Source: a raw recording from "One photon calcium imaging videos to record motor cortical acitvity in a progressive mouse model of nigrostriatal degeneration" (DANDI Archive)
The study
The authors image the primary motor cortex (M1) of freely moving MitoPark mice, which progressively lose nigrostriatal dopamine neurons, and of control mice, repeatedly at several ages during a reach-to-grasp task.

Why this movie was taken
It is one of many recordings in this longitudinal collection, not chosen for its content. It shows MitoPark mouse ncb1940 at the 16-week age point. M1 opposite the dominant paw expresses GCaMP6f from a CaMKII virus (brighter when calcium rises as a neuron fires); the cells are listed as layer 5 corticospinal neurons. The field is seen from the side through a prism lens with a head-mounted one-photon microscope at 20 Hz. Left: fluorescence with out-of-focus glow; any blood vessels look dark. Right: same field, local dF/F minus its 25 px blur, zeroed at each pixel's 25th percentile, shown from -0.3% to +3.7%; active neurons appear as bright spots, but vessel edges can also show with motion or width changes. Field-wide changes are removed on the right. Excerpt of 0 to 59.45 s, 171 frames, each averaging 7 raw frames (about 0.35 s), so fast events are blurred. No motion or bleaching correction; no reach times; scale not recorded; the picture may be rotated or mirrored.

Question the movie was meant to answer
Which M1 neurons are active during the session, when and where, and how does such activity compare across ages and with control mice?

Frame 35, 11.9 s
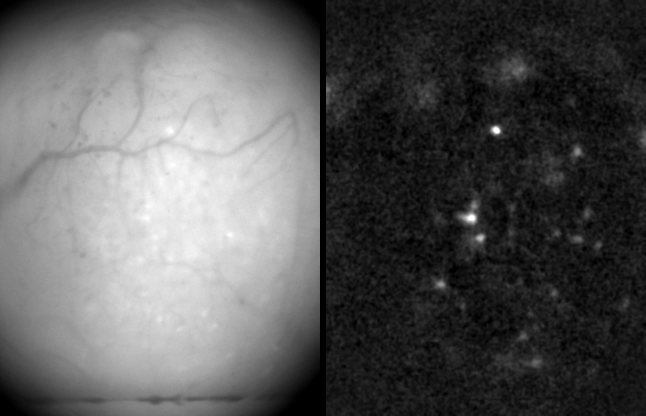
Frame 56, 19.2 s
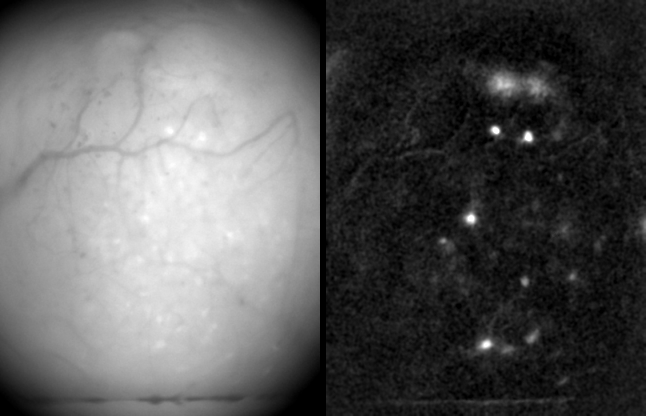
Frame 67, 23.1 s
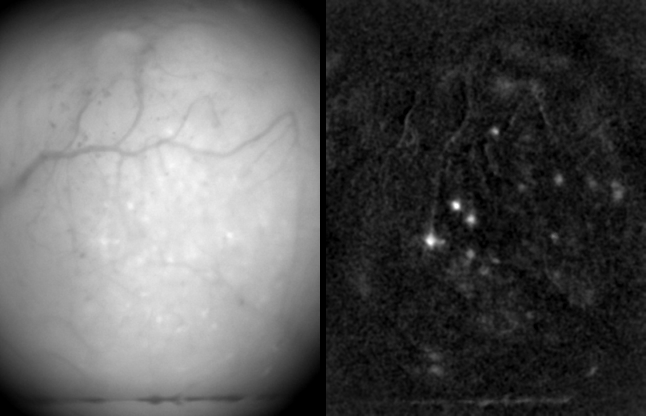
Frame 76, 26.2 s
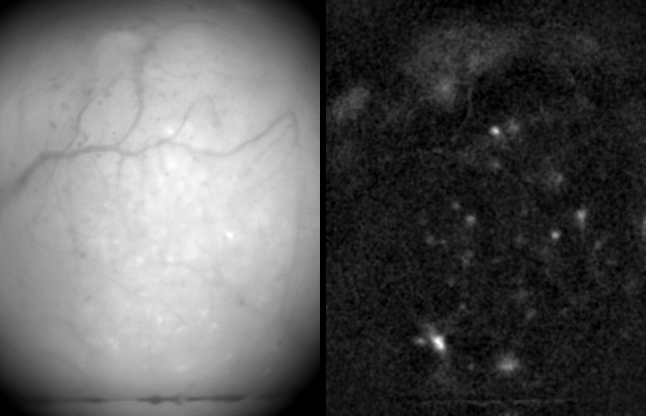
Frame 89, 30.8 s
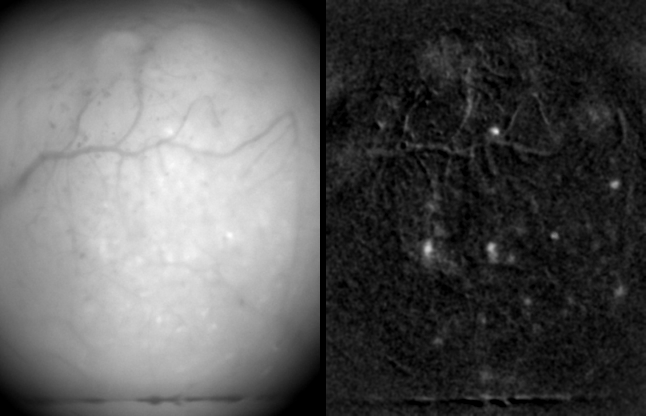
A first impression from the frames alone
Two broad glows mirror the spacing of two co-active compact cells, as expected of two apical tufts. Seen: at 18.5-20.3 s two compact cells are bright side by side. At 19.2-20.3 s two separate glows sit farther out, one above each cell, with nearly the same spacing and the same small sideways offset. The glows outlast the right-hand compact cell (22.0 s) and are faint by 23.1 s. My earlier notes treated these glows as independent of nearby cells, and the matched geometry weakens that reading. Other bouts of the left cell (10.1, 28.7 s) show no glow at the matching place. Inference: these may be the tufts of the two cells, lit by dendritic calcium in this bout only, so soma and tuft would couple conditionally. Established: layer 5 pyramidal tufts can produce long dendritic calcium events only loosely tied to somatic spikes. Chance alignment with two defocused somata remains possible.

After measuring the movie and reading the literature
Paired glows above two cells: probably chance alignment
Two blurry glows really did light up above two bright nerve cells at matching spacing, but only one of the cells switched on with them, that cell fired just once in the minute, and each glow was also seen once without the cell below it, so they are more likely other, blurred neurons than these cells' upper branches.

Layer 5 pyramidal cells send a trunk toward the brain surface that ends in a tuft. The first reader saw two compact cells and, above each, a broad glow, and proposed that these were the cells' tufts, lit in one bout only.

What could not be tested comes first. No focus series or sparse labelling exists here, and the right cell fires once in the clip, so its link to the glows rests on one event.

The picture is real. In motion-corrected raw fluorescence the cells are 32.5 px apart and the glows 30.5 px, each glow about 50 px above its cell. The display's blur subtraction did not create it. Averaging to 0.35 s prevents ordering of faster events, and the one-minute excerpt is why the right cell has a single event.

The left pairing fails. The left glow crosses threshold at 0 of 5 left-cell steps outside the bout, and inside it follows the right cell instead. The right pairing is 1 of 1. Against it, one event at the right-glow place matches the bout's glow in position, width and shape (r 0.94) while both cells are silent (frames 163-164), and one left-glow event (frame 141, r 0.82) comes without the left cell. Other flashes at these places, at frames 91 and 137, are narrower and shifted, so they are probably neighbours and I do not count them. In identified layer 5 neurons, almost every tuft event is also seen in the soma.

Blur is ordinary in this part of the field: event width doubles from 8-9 px in the middle to 17-21 px near this edge. Neurons outside the focal plane are an established source of such signals.

Several measurements oppose my reading. The right cell ranks 2nd and 3rd of 130 sources for the two glows, with shift-test p of 0.031 and 0.006, all from one event. The moment was not unusually busy (74th percentile), so a population burst does not explain the coincidence. The right cell has a faint blip near the left glow's event at frame 141. The geometry is matched by only 4% of time shifts, though chosen after the fact, and the 14-week movie of this mouse shows a weak, uncorrected excess of similar pairings.

I conclude, by inference and at about 70%, that the glows are separate blurred sources. One tuft per cell is unlikely (5%). Two branches of the right cell's tuft remain possible (15%). This covers two glows in one minute of one mouse; nothing follows for dopamine loss. The likely source preprint does not report it in the passages read.

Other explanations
Both glows are branches of the right-hand cell's tuft: about 15%. For: both start within about 2 frames of its only event; (a) and (d) above. Against: right glow at 163-164 and left glow at 141 occur singly, the first with that cell silent. Not excluded.
Two tufts, one per cell (the reader's idea): about 5%. For: spacing. Against: left glow ignores 5 of 5 left-cell steps outside the bout, and each glow has one matched event without its own cell.
Glows as dendrites of unseen neurons, not blurred somata: within the 70%, not separable here; labelling was pan-pyramidal CaMKII.
Motion, vessel or display artefact: about 3%. The glows are in raw dF/F and rise 1-1.8% (annulus-corrected or local), with residual motion at most 0.6 px.
Scattered light from the cells: about 3%. The left cell is nearly as bright in other bouts without a glow, and the right glow occurs with both cells silent.
Other: about 4%.

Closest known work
Nearest: PMC5871355 (opened, passages), CNMF-E: one-photon microendoscope data contain large blurry background from neurons outside the focal plane, on the same timescale as cells. Same as the favoured explanation; nothing is left as new under it.
PMC6974354 (opened, passages): two-photon soma, trunk and tuft imaging in mouse V1 layer 5. Almost all tuft events appear in the soma; about 40% of somatic events fade before the tuft. Conditional soma-to-tuft coupling is therefore already known. Differs: one cell's compartments were identified there; not here.
PMC13537764 (opened, passages): tufts and somata of frontal L5 ET neurons; authors suspect most tuft activity coincides with global events and somatic spiking, and note that hemi-trees can act independently.
PMC7001879 (opened, passages): layer 2/3 and 5 apical tuft signals in barrel cortex.
PMC13252005 (opened, passages): likely source preprint.

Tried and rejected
My first version said that the glows fire without the cells at five frames (91, 107, 137, 141, 164) and counted 6 left-cell events outside the bout. A footprint check and one fixed threshold cut this to one matched event per glow and 5 left-cell steps: 91 and 137 look like neighbouring sources, 107 (and a left-cell event at 133) were picked by eye. It also dropped the field-wide bout argument. The second bump near frame 61 is not used: it coincides with about 0.6 px of motion, and the difference image does not show it. Raw uncorrected traces correlate at 0.6-0.78 everywhere from shared signal. Outside-bout right-cell correlations have no power (no event). Registration to the 14-week movie reached r 0.65; source identity across ages is uncertain. Micrometre distances not used: scale not recorded.

